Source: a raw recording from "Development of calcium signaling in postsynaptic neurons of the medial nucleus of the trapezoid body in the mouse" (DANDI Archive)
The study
The medial nucleus of the trapezoid body (MNTB) is an auditory brainstem relay of glycinergic neurons, each driven by a giant glutamatergic synapse, the calyx of Held. The authors imaged calcium in brainstem slices from mice aged one day to three weeks, spanning hearing onset at about day 12, while giving transmitter receptor agonists or trains of electrical stimuli.

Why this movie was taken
It is one of many recordings made to compare ages and receptors; it was not chosen for what it shows. Postnatal day 1 mouse, sex unknown, MNTB slice, GABA and glycine applied (the session name says only GABA); times, order and doses are not stored. Widefield GCaMP fluorescence, brighter when calcium rises. Left: fluorescence, fixed contrast, not bleaching-corrected. Right: dF/F against the first 40 s, with a rough linear bleaching correction using the last 40 s; dark grey is no change, black -5.4%, white +16.2%. Motion is uncorrected: paired light and dark edges suggest tissue movement, slowly darkening cells may be bleaching, and bands or uniform shifts may be optical. 199 frames, about 3 s apart, 0 to 594.9 s; pixels binned 2x2; scale not recorded; the picture may be rotated or mirrored.

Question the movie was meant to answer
Does calcium in MNTB cells at this age change when GABA and glycine are applied, and if so, in which cells, when and for how long?

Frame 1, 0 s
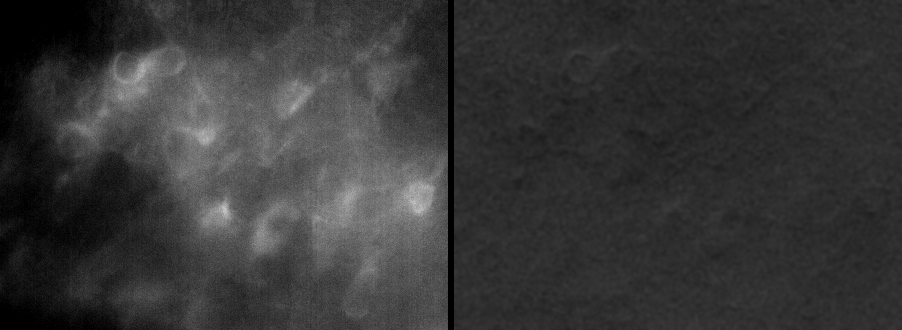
The MNTB neurons in this slice come from a one-day-old mouse, about eleven days before hearing begins. In the mature nucleus, each glycinergic neuron is driven by one calyx of Held, but other work shows that at this age the inputs are mostly small, competing terminals, with calyces forming over the next few days. GABA and glycine open chloride channels, and their effect depends on the cell's chloride gradient. Newborn neurons generally hold high internal chloride because import by NKCC1 outweighs export by KCC2, so chloride leaves and the cell depolarizes. If that depolarization is strong enough, voltage-gated calcium channels open and GCaMP should brighten; if it is weak or merely shunts the membrane, calcium may barely change. The experiment tests which applies here.

For now the cells appear to be at rest. Several somata stand out, some as bright rings around a dimmer centre, probably GCaMP in cytoplasm surrounding a nucleus that largely excludes it, amid haze from out-of-focus cells and neuropil. Brightness differences between cells could reflect expression or depth as much as resting calcium. The dF/F is nearly flat, as expected within the reference period; the faint ring outlining one soma is more likely slight tissue movement than calcium entry.

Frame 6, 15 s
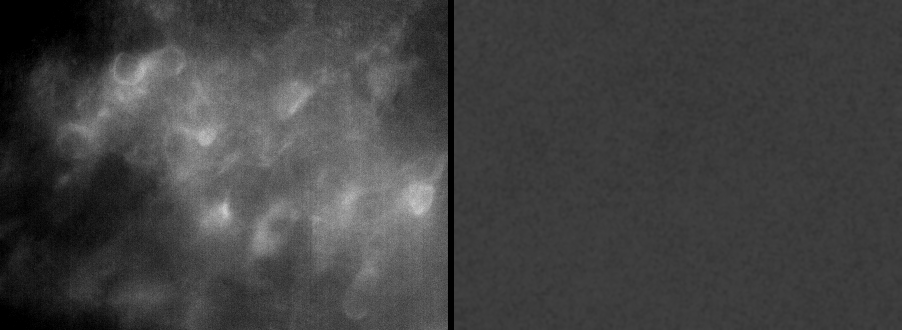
The MNTB neurons show no soma or stretch of neuropil with a calcium rise of its own, but the tissue as a whole is already brightening. From the first frame to 15 s the dF/F climbs by about 1.3 percentage points across the field, including the dim region with few visible cells. Calcium entry should instead favour individual cells, so this drift is more likely optical, or the slice and lamp settling as recording starts. The faint outline around one ring-shaped soma fades within about 9 s, which supports the earlier reading of slight tissue movement.

The lack of cell-by-cell activity is plausible for a slice. Before hearing begins, bursts that start in the cochlea are known to drive auditory brainstem neurons, but cutting the slice removes that source, leaving only local or spontaneous release. Single spikes or brief small transients could still be missed with about 3 s between frames. There is no sign so far that GABA or glycine has reached these cells, but this is a rising baseline, not a stable one.

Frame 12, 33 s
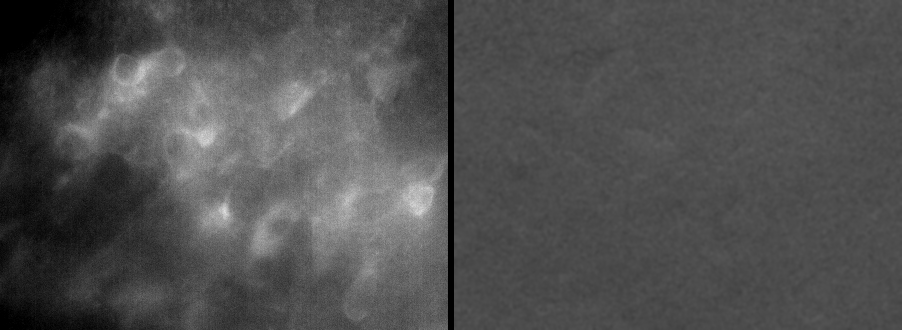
The MNTB neurons still show no calcium response of their own. The whole field keeps climbing at the steady pace it has had since the first frame, reaching roughly 1% above reference by 33 s, a total gain of nearly 3 percentage points, with no soma rising sharply above its neighbours. Such an even ramp, present from the moment imaging begins, fits lamp or focus settling better than the arrival of an agonist. A weak, diffuse calcium rise in neuropil and out-of-focus cells cannot be excluded, because widefield haze would spread it.

From about 27 s, faint texture emerges, including a slightly lighter patch beside a bright central soma. Lighter and darker traces also appear near the paired ring-shaped cells, which suggests small tissue movement more than calcium entry through voltage-gated channels. The reference period includes this ramp, so small responses would be judged against a moving baseline. A chloride-driven depolarization would be more convincing if whole somata brightened distinctly and then recovered.

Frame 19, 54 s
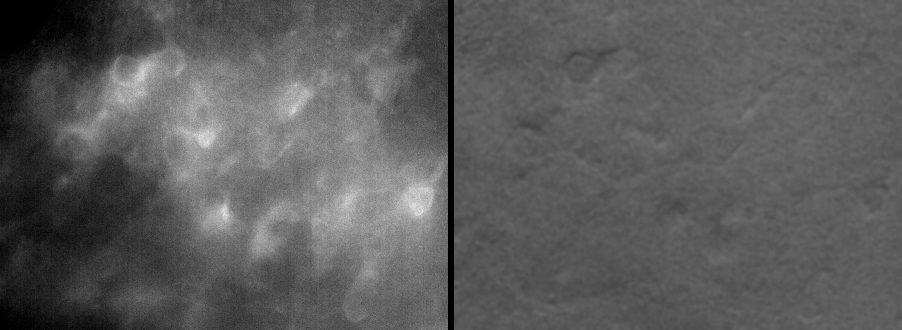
The MNTB neurons still show no calcium rise that can be assigned to individual cells; instead, the tissue around them is slowly shifting. From about 36 s, dark and light edges strengthen together along the ring-shaped somata, the neighbouring cells and an oblique, process-like structure. Dark edges lie mostly on the same side of these structures, as expected if the slice slides or changes focus as one piece. Calcium entry through voltage-gated channels should instead brighten the cytoplasm of whole somata. The streak beside the elongated soma grows steadily to 54 s, but its dark partner makes movement the better explanation.

The field-wide lift also continues, to roughly 2-3% above reference, including regions with few resolved cells. Slice relaxation or a change in bath flow could cause the movement, possibly as solutions are switched, but the frames cannot show this. A weak, diffuse depolarization by GABA or glycine remains possible, though any small response would now be harder to separate from movement.

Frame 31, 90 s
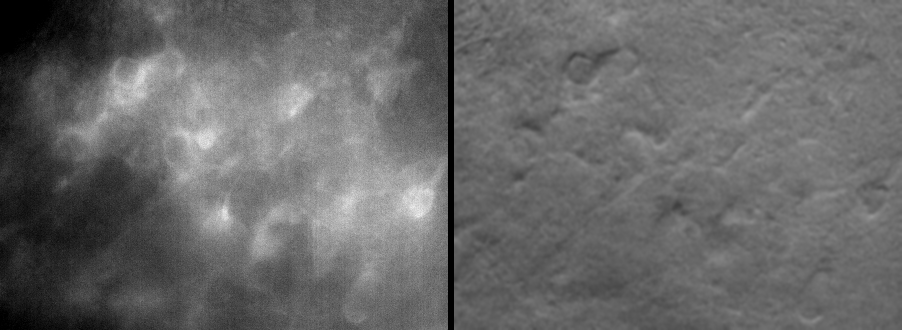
The MNTB neurons still show no calcium response that can be assigned to a cell, while the slice keeps creeping. Between 54 and 90 s the paired dark and light edges sharpen along the same somata and oblique processes and spread into fine relief across the tissue. One ring-shaped soma loses definition while another, nearer the centre, becomes clearer, so the movement probably includes a change of focal depth. The streak beside the elongated soma strengthens, but it stays a narrow strip rather than filling the cell, as entry through voltage-gated channels should.

The field-wide lift reaches just under 4%, but not smoothly: it rises by 66 s, drops everywhere by just under 1 percentage point at 69-72 s, recovers by 75 s, and dips again for a single frame at 87 s. A simultaneous dip across cells and cell-poor tissue suggests that illumination or another optical change contributes. Diffuse depolarization by GABA or glycine cannot be excluded, but no soma yet supports it.

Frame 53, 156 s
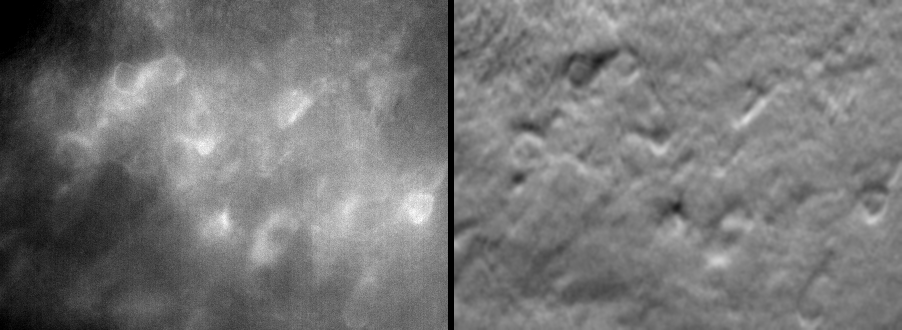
The MNTB neurons still give no calcium response separable from movement, but the slice is jolted. The tissue creeps until 117 s, then between 117 and 123 s it shifts abruptly, and the paired dark and light edges strengthen together along somata and oblique processes; afterwards it slides on more smoothly. The ring-shaped soma near the centre, clear at 90 s, fades away while the paired rings sharpen, so a change in focal depth is involved. A solution switch could cause such a step: a recording from another mouse in this set also jolts near 120 s. No switch is visible or logged here, however.

The jolt does not raise the overall signal. The field-wide lift flattens near 4.7% from about 105 to 153 s, before and after the step alike, then jumps by nearly 1 percentage point everywhere at 156 s without another jolt. One frame cannot yet separate a new rise from flicker.

One soma below the paired rings emerges as a whole ring, the shape expected if calcium rose in cytoplasm around a nucleus. However, it appears with the step, beside a deepening dark edge, and does not recover, so the cell more likely came into focus. Depolarization by GABA or glycine remains possible but unproven.

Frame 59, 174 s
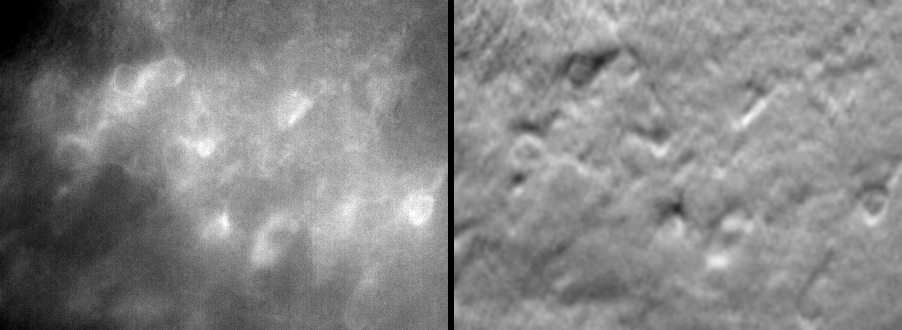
The whole field of MNTB neurons and neuropil now begins a second, distinct rise: from its plateau near 4.7% the lift climbs to about 7% by 174 s, turning upward sharply between 153 and 156 s. Somata, neuropil and cell-poor tissue rise together by about 2%, and no soma stands out clearly as a filled or ring-shaped responder. The slice slides on smoothly, faster than before its earlier jolt, but does not jump at this onset, so a sudden displacement does not explain it. Other recordings in this set, including one from a three-day-old mouse, also turn upward near 150 s, which would suit agonist arriving on a shared schedule.

A diffuse rise could be calcium in many out-of-focus somata and dendrites, blurred by widefield haze, if GABA and glycine are depolarizing cells enough to open voltage-gated channels. A change of solution could also alter the optics or the tissue's background fluorescence everywhere, and an even rise without cell outlines cannot tell these apart.

The streak beside the elongated soma and the patches around the curved soma gain only slightly, with their dark partners, as expected from continued sliding. The soma below the paired rings stays a ring without rising above its surroundings, which favours a cell held in focus over a calcium plateau.

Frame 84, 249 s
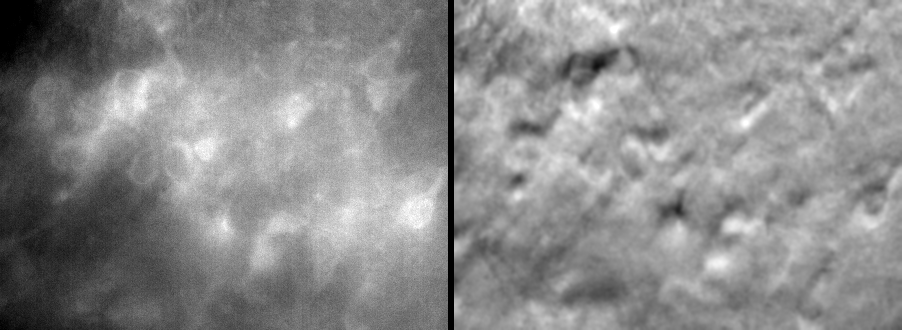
The diffuse rise in the MNTB slows and holds: the field-wide lift reaches about 8% by roughly 205 s and stays there until about 246 s, before a small drop at 249 s no larger than earlier flicker. A plateau of about 40 s would fit sustained depolarization by GABA and glycine with steady calcium entry, but a lasting optical or background change after a solution switch would look the same. In-focus somata still do not clearly outpace their surroundings. In another recording from the same mouse, by contrast, single somata brightened by 6-7% while the tissue between them stayed flat, so a strong response of that kind would have been visible here.

The slice keeps sliding, then jumps in focal depth between 234 and 237 s. Two thin-walled ring-shaped somata emerge beside the bright central soma, and an angular cell with processes sharpens across the field, while one of the paired rings fades and the elongated soma softens. The soma below the paired rings also loses its crisp outline as its neighbours sharpen, as a cell passing through focus would. Patches between it and the paired rings brighten slowly while the dark area above deepens, again mainly displacement, though a weak contribution from out-of-focus cells cannot be excluded.

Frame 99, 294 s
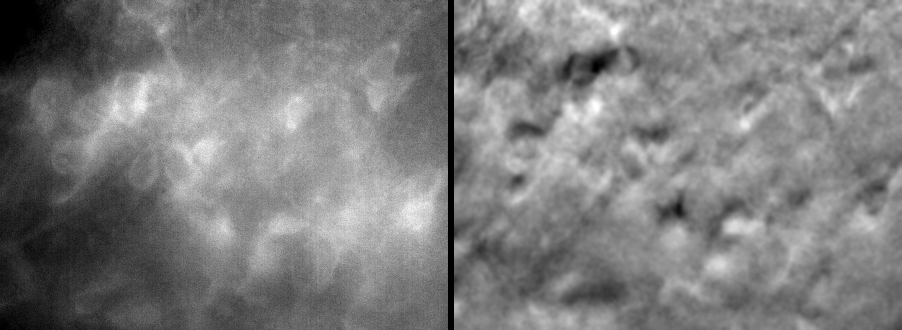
The diffuse signal across the MNTB now falls: from about 250 s the field-wide lift declines steadily, from about 8% to 6.2% by 294 s, in somata, neuropil and cell-poor tissue together. Such a fall after a plateau would fit agonist leaving the bath and calcium being cleared by pumps and exchangers, but the evenness also fits bleaching, an optical return after a solution change, or the linear bleaching correction. No soma shows a recovery of its own that would decide.

The slice meanwhile keeps creeping, bringing one layer of cells into focus as another leaves. By 294 s the two thin-walled rings beside the bright central soma and the angular cell with processes have sharpened further, and a small ring near the paired somata becomes clearer. The bright soma at the field's edge and the one below the paired rings blur, and the elongated soma dims and narrows. The bright patches below the paired rings and the streak beside the elongated soma weaken slightly, while most paired edges persist. Cell-specific, GABA- or glycine-driven calcium entry remains unsupported, though a small response could be hidden.

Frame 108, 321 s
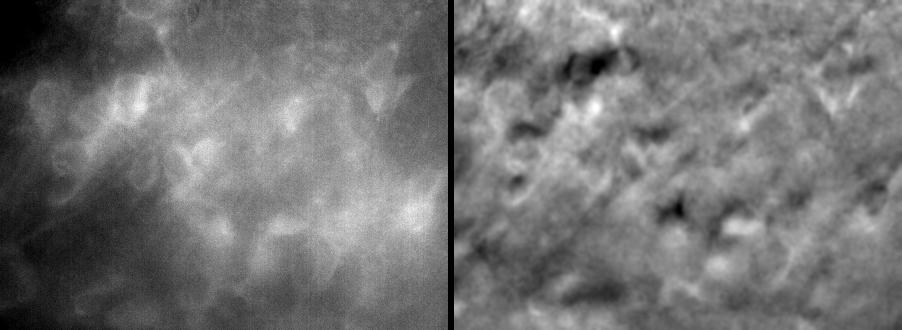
The diffuse signal across the MNTB continues to fall between 294 and 321 s, by about 1 percentage point, in cells and cell-poor tissue alike; no neuron shows a calcium rise of its own. Slow clearance after a diffuse agonist response, bleaching or an optical return would all give such an even fall. The paired rings, the thin-walled rings and the angular cell hold nearly the same shape, and the strongest light and dark patches stay put, so the slice is creeping only slowly. The bright soma at the field's edge dims slightly, which fits defocus at least as well as calcium clearance.

Faint oblique banding, strongest at 321 s, also crosses somata, neuropil and cell-poor tissue. Calcium entering through voltage-gated channels should follow cell outlines, so an optical cause is more likely, although parallel fibres shifting slightly in focus could contribute.

If GABA or glycine is still in the bath, these cells are not answering with a detectable new calcium rise; a chloride conductance that shunts the membrane or depolarizes it only weakly could leave GCaMP this quiet. Without application times, however, absent agonist would look the same.

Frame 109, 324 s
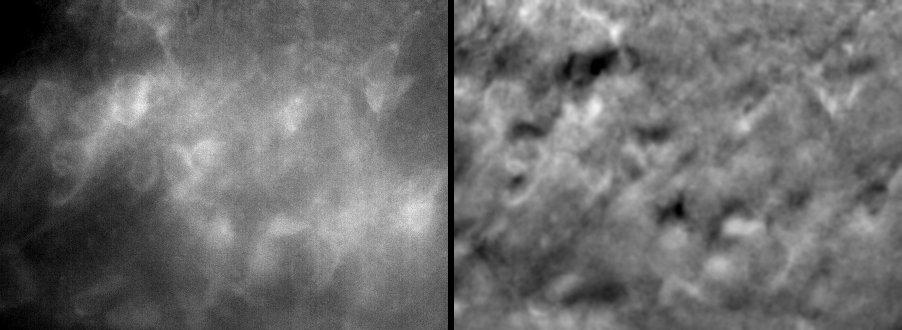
The MNTB neurons show no calcium change over this single 3 s step. The streak beside the elongated soma, the bright edges of the angular cell and the dark patches around the paired rings all keep their shape and place, so neither the cells nor the slice moved appreciably. The whole field dims very slightly, in somata, neuropil and cell-poor tissue together. Calcium clearance would not be expected to act so evenly in so short a time, and a shift this small is within frame-to-frame optical flicker.

A strong, synchronous depolarization by GABA or glycine that opened voltage-gated channels would probably brighten several somata within one or two frames, and none does so here. This adds little about agonist action, since it could mean no agonist yet, a weak or shunting chloride conductance, or a response too small to see.

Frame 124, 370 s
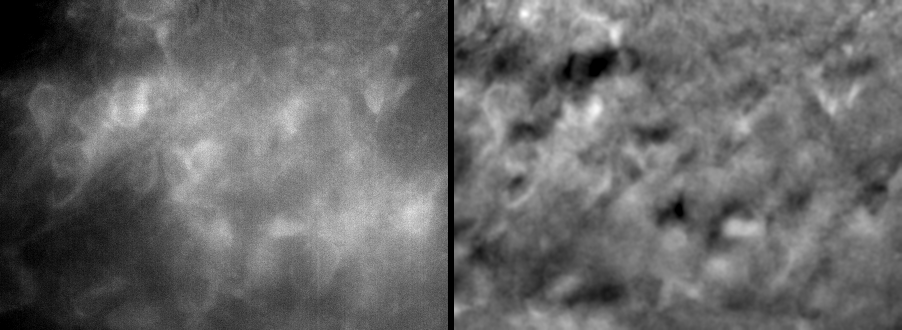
The MNTB neurons still give no calcium response separable from movement between 324 and 370 s; the slice only creeps a little further. The wall of one soma near the dim edge of the tissue gradually gains definition, while the small ring closer to the central cells softens by 370 s, as expected if cells at slightly different depths are passing through focus. The dark patch over the paired rings deepens slightly and a small bright spot beside them strengthens, both too gradually to mark a response onset.

The field-wide signal keeps sinking, by about 1 percentage point once the flicker at 324 s has passed, continuing the decline that followed its plateau. Bleaching, optical drift or slow clearance of a diffuse calcium rise could each contribute, and the even fall does not separate them. No soma brightens distinctly and recovers, so nothing in this stretch marks a new arrival of GABA or glycine. A chloride conductance too weak, or too shunting, to open many calcium channels would look the same as no agonist.

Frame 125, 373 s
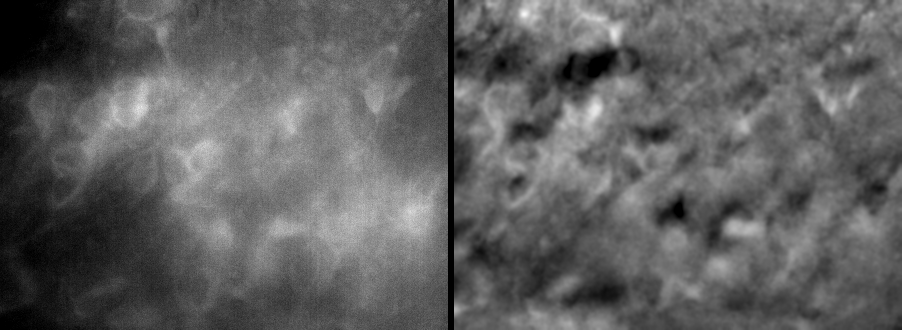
The MNTB neurons show no calcium change over this 3 s step. The thin-walled somata at the dim margin of the tissue, and the curved process running past them, keep their outlines, with at most a slight sharpening of one wall that is no larger than frame-to-frame flicker. The angular cell, the bright patches and the dark patch over the paired rings also stay as they were.

The tissue dims faintly, unevenly and with a hint of oblique banding, across somata, neuropil and cell-poor areas alike. Calcium clearance or a drop in entry should follow cell outlines, so this is more likely optical. One quiet step says little about GABA or glycine: it argues only against a strong, synchronous opening of voltage-gated calcium channels at this moment, not against a weak or shunting chloride conductance.

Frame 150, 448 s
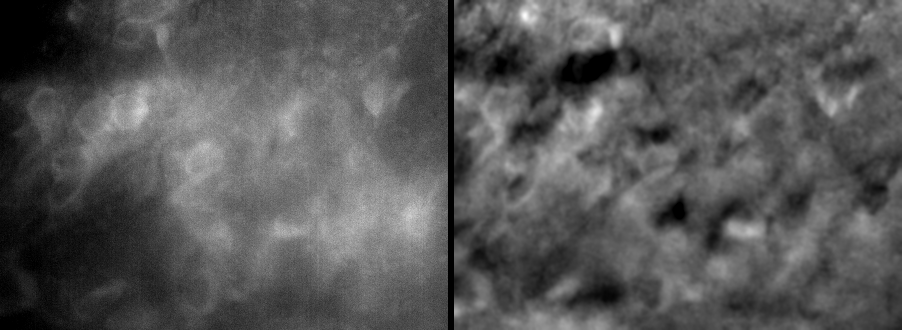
The MNTB neurons still show no calcium rise separable from movement between 373 and 448 s, while the slice creeps steadily through focus without a jump. The central soma resolves from an uneven bright patch into a rounder, more complete ring, and another ring appears beside the brightest soma. Meanwhile, thin-walled outlines nearby fade. Cells exchanging sharpness in this way are better explained by a change in depth than by calcium entering some and leaving others; the central soma gains an outline without a clear rise in overall brightness.

The whole field sinks gradually, to about 2% above reference, in somata, neuropil and cell-poor tissue alike. Slow clearance after a diffuse GABA or glycine response could contribute, since a field-wide rise did begin near 153 s, but no single cell showed an onset of its own then. The linear correction also ties the recording's end to its baseline, so part of this return is built in. A weak or shunting chloride conductance remains compatible with this quiet.

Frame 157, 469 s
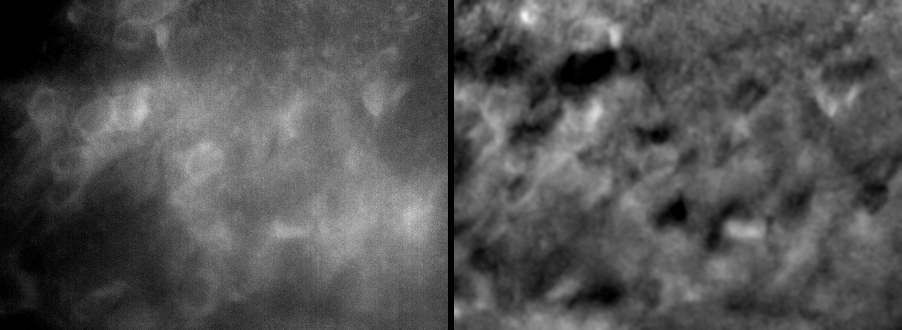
The MNTB neurons show no calcium change separable from drift between 448 and 469 s, and the slice is now creeping at only about half its pace in the first 100 s. The central ring-shaped soma, the thin-walled cells at the dim margin and the angular cell keep their outlines. The streak beside the elongated soma and the dark patch over the paired rings also stay in place. The tissue darkens only faintly and unevenly, with straight oblique edges that cut across somata and neuropil. Calcium clearance should respect cell borders, so these edges are more likely optical.

With over three-quarters of the recording gone, it becomes less likely that GABA and glycine simply have not arrived. If the field-wide rise that began near 153 s marked their arrival, its decline since about 250 s would fit their departure, and the present quiet would say little about their action. A chloride conductance that shunts the membrane, or depolarizes it too little to open many calcium channels, remains a candidate for the lack of clear somatic responses.

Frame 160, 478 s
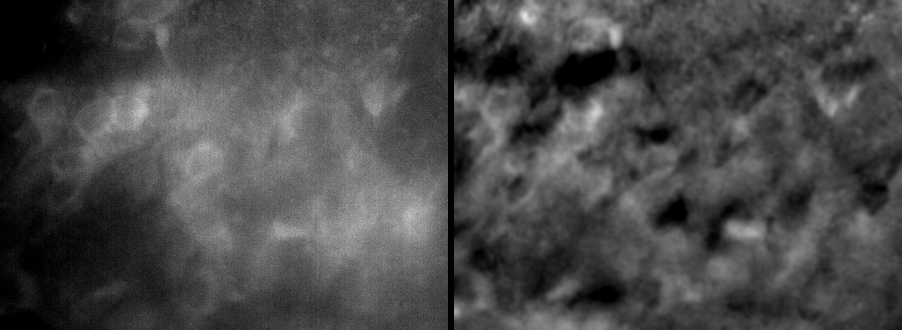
The MNTB neurons show no calcium change between 469 and 478 s. The ring-shaped somata and curved process at the dim margin of the tissue, the central soma and the angular cell all keep their outlines, and the streak beside the elongated soma and the dark patch over the paired rings stay in place, so the slice is nearly still. The whole field flickers, darker at 472 s, lighter at 475 s and darker again at 478 s, by under 1 percentage point each time, in cells and in the cell-poor tissue between them. A calcium rise followed by clearance through pumps and exchangers should instead follow individual somata and last longer than one frame, so this is optical.

With movement this small, a strong synchronous opening of voltage-gated calcium channels should have been easy to see, and none occurs. That says nothing about chloride current itself: GABA or glycine could be shunting these membranes without changing GCaMP, or could be absent at this moment.

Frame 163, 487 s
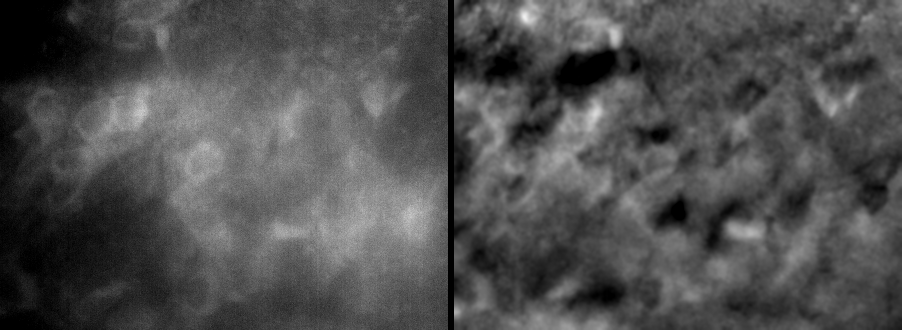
The MNTB neurons show no calcium change between 478 and 487 s. The central soma looks slightly crisper as a ring by 484-487 s, but its cytoplasm does not clearly brighten, so a small focus shift explains this better than calcium entry. The angular cell, the streak beside the elongated soma and the dark patch over the paired rings all hold. The whole field lightens slightly as the dip at 478 s recovers, in cells and the space between them alike, which is the optical flicker already noted.

This continued quiet has a limit as evidence: no cell has yet shown a clear calcium transient of its own in this recording, so the frames do not prove that these particular neurons could report one. Another recording from the same mouse does contain somata that brighten clearly, so an indicator that fails throughout this animal is unlikely. A weak or shunting chloride conductance remains plausible, but so do unhealthy cells in this field, or absence of GABA and glycine at this moment.

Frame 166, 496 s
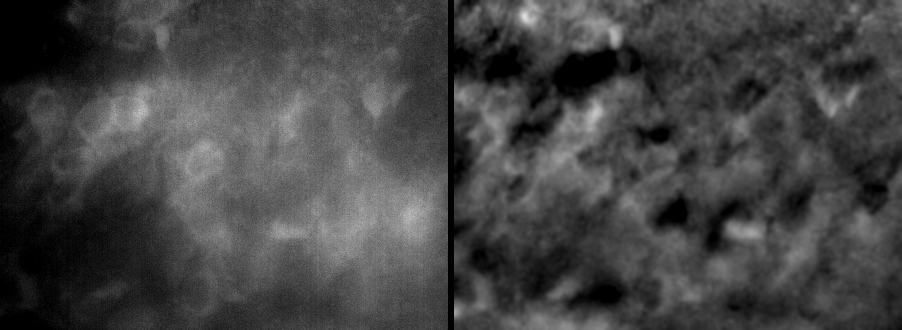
The MNTB neurons show no calcium change between 487 and 496 s. The central ring-shaped soma, the marginal cells and the angular cell keep their outlines, and the dark patches and the streak beside the elongated soma stay in place, so the slice is almost still. The tissue dims slightly at 490 s, partly recovers at 493 s and dims again at 496 s, in somata and the spaces between them alike. Calcium clearance would not be expected to reverse everywhere within 3 s, so this is more likely optical flicker.

The quiet is also weak evidence against inhibition. If GABA or glycine were holding these membranes below the threshold of voltage-gated calcium channels, GCaMP would darken noticeably only if the cells had been admitting calcium at rest, and no earlier spontaneous transients reveal such entry. Inhibition, shunting and absent agonist would therefore look much alike here.

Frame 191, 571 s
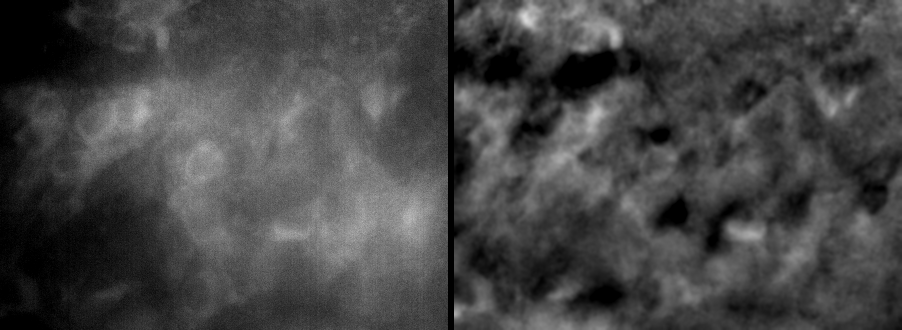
The MNTB neurons still show no calcium rise separable from movement between 496 and 571 s, while the slice keeps up its slow creep through focus without a jump. The ring-shaped somata at the margin lose some crispness, whereas the central soma becomes a more even ring and an oblique process near the angular cell stands out slightly more. Outlines change gradually, without any whole soma brightening and recovering, so a small change in depth explains this better than calcium entering or leaving particular cells. The field-wide signal has stopped falling clearly and holds within about half a percentage point.

The streak beside the elongated soma and the dark patch over the paired rings persist almost unchanged. A calcium response would usually decline through clearance, desensitization or agonist washout; such lasting patterns fit tissue that has moved and not returned. A sustained calcium change is not strictly excluded, and the bleaching correction would partly hide one that was slow and field-wide. Weak or shunting GABA and glycine action therefore remains possible, but undemonstrated.

